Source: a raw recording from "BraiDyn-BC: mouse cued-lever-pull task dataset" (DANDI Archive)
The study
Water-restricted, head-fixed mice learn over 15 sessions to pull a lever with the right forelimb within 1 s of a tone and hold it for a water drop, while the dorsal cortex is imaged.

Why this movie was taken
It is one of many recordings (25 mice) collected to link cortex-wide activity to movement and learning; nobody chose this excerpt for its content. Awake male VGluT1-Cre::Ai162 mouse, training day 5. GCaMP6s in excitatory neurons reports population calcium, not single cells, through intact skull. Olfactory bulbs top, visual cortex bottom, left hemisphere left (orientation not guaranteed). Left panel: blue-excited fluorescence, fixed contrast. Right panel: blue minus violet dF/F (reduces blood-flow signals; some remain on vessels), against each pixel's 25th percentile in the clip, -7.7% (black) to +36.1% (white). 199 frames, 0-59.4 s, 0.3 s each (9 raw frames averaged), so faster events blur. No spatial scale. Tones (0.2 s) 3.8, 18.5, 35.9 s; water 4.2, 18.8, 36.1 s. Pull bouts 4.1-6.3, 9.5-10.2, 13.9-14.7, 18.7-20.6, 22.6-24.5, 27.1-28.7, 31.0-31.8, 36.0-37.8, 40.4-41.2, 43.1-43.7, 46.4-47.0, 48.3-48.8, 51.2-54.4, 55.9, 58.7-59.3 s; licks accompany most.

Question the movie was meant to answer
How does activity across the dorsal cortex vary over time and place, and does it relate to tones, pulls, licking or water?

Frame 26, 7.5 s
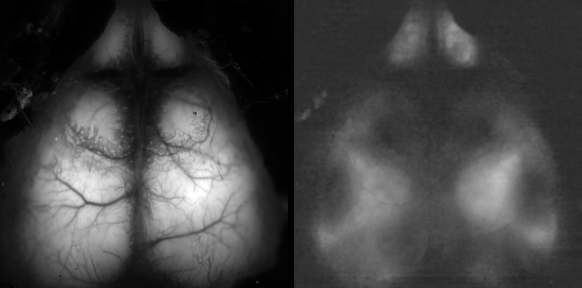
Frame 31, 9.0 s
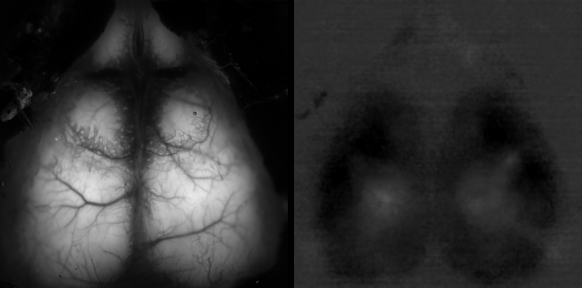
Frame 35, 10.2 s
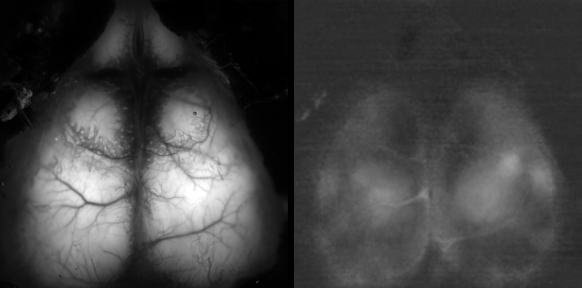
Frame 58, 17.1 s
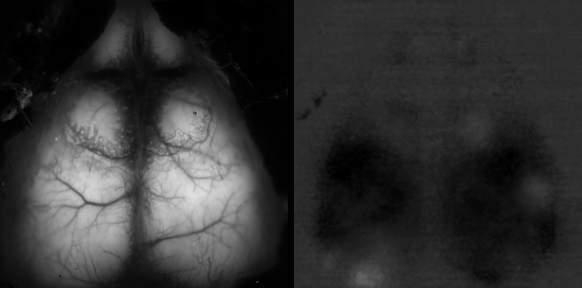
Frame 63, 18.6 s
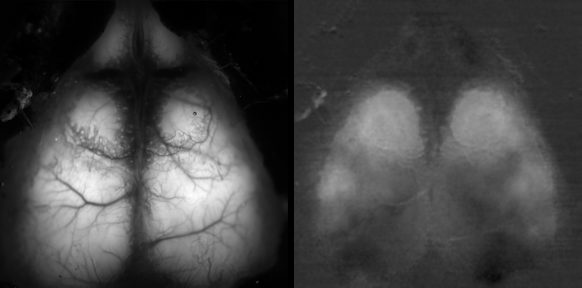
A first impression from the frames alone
Olfactory bulb signal trails limb cortex and outlasts it after movement. Seen in frames: the bulbs are strong at 7.5, 28.8, 33.3, 42.3 and 55.8 s, and stay raised at 33.3, 42.3 and 57.6 s when frontal and lateral cortex is already below baseline. The summary puts the lag behind limb cortex at about 0.3-0.6 s and the peak where body load peaks. Established: mitral and many tufted cells, and cortical feedback axons, are VGluT1-type glutamatergic, so GCaMP could report bulb output or feedback. Respiration during locomotion also changes bulb oxygenation [PMC6893036]. Inference: a sniffing or exhalation change tied to body movement may reach the bulb with no odour task. Blood signal is the main rival.

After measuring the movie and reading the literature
Smell centres brighten just after body movements
In six one-minute clips from four head-fixed mice, the calcium-indicator signal in 11 of 12 olfactory bulbs followed limb-sensing cortex by about 0.2 to 0.6 seconds around body movements; why it does so was not tested.

What is untested comes first: no breathing trace, pupil trace, GFP mouse or raw violet movie was available, so the cause of the bulb signal is open.

What is seen is an order of activation. Around movements frontal cortex brightens first, then limb cortex, then the olfactory bulbs. In the main movie the bulbs trail limb cortex by 0.50 and 0.55 s at r about 0.8 (null 95th percentile 0.27), in both halves of the clip. Aligned to pulls, the peaks fall at 0.3, 0.9 and 1.5 s. The first reader's frames hold: at 33.3 and 42.3 s the bulbs are at 3-9% while frontal cortex is below baseline. "Outlasting" is weaker: against limb cortex 9 of 13 falls are later here, 53 of 70 over six movies. The contrast with frontal cortex is large partly because frontal cortex runs early.

The lag is present in 11 of 12 bulbs, six clips, four mice, at 0.21-0.60 s. One dim bulb shows none, and one movie's lags are shorter than a frame. Frame-to-frame changes give shorter lags (0.12-0.53 s in the other lagging bulbs and main), so the exact delay depends on method. The lag is present in the single resting clip, so tone and reward are not required.

Processing did not create it: blue fluorescence alone shows the lag, and image shift is at most 0.05 px. Blood is unlikely in three movies (two mice), where an in-phase violet rise can be at most 12% of the blue signal. It is not excluded in the other three, the resting clip included, because their bulbs are dim and the corrected panel damps dim pixels.

Later recruitment and slower kinetics cannot be separated. A delay and a leaky integrator fit about equally, and rises lag clearly more than falls in only two of six movies, with one reversed. Breathing is a plausible driver, since locomotion raises breathing rate (PMC6893036) and sniffing shapes bulb GCaMP signals (PMC3610170). Arousal or cortical feedback is about as plausible; the bulb tracks visual cortex in the main mouse but not in rec_16130840.

The source paper already says, for one example session, that the bulb trace matches pupil dilation, which follows pull onset, unlike motor and somatosensory areas. What remains new is the lag in seconds, its repeat across clips and at rest, and a partial blood check: a modest addition.

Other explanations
1. Blood oxygenation or volume as main source: about 12%. For: PMC6893036; positive violet correlations; not excluded in 3 of 6 movies. Against: violet bound 12% or less of blue in 6 bulbs of 3 movies.

2. Slower cell or indicator kinetics, not later recruitment: about 35% as contributor. Delay only r=0.825, leak only 0.80, both 0.83 in main: not separable. Rises lag clearly more than falls in only 2 of 6 movies, both from one mouse (0.80/0.31, 0.83/0.08 s); about equal in 3, and reversed in rec_16130978 (0.07/0.39 s). So this test does not decide.

3. Arousal (pupil-linked) drive or cortical feedback: about 40% as main driver. Untested. For: the source paper links bulb and pupil. Against a single shared signal with visual cortex: r=-0.14 in rec_16130840; but r=0.72-0.85 in the three clips of the main mouse.

4. Water, licking, retronasal odour: under 10% as sole cause; the lag is present in the one resting clip, though its few licks coincide with pulls.

5. Motion or scattered light: under 5%. The gap control is damped, so weak.

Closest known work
Nearest: PMC12307678 (opened, passages). Same dataset and same late bulb behaviour, described by pupil match. Left as new: a lag in seconds, its presence in one resting clip and 11 of 12 bulbs, and a partial blood check.

PMC6893036 (opened, passages): locomotion and breathing raise oxygenation, including the bulb. Oxygen, not calcium.

PMC3610170 (opened, passages): sniffing shapes bulb GCaMP2 in awake head-fixed mice; authors argue against haemodynamics. No limb cortex.

PMC7378796 (opened, passages): sniff-locked bulb cells; cites that faster sniffs tend to depolarise tufted and hyperpolarise mitral cells, so the sign of a population sniff signal is not obvious.

PMC4080262 (not opened; abstract): imaging of feedback axons in the bulb.

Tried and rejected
- A signal locked to the end of the pull: bulb peak time follows bout duration (slope 1.35, r=0.93 in main), but so does limb (1.10, r=0.95); other movies 0.13-0.90. Withdrawn.
- Bulb onset/offset asymmetry as proof of late recruitment: 2 of 6 movies only. Withdrawn as evidence.
- Violet estimate as an exact trace: damping makes it unusable in rec_16130978 and rec_16131058 and ambiguous in the resting clip; replaced by an upper bound.
- Independent left and right bulbs: r=0.73 in rec_16130840, 0.56 in rec_16131058 (dim bulb), 0.94-0.97 in the other four. Not claimed.
- Fine timing against body load: only 2 s bins.
- Literature searches gave no direct match outside the source paper; matching was on titles and abstracts only.

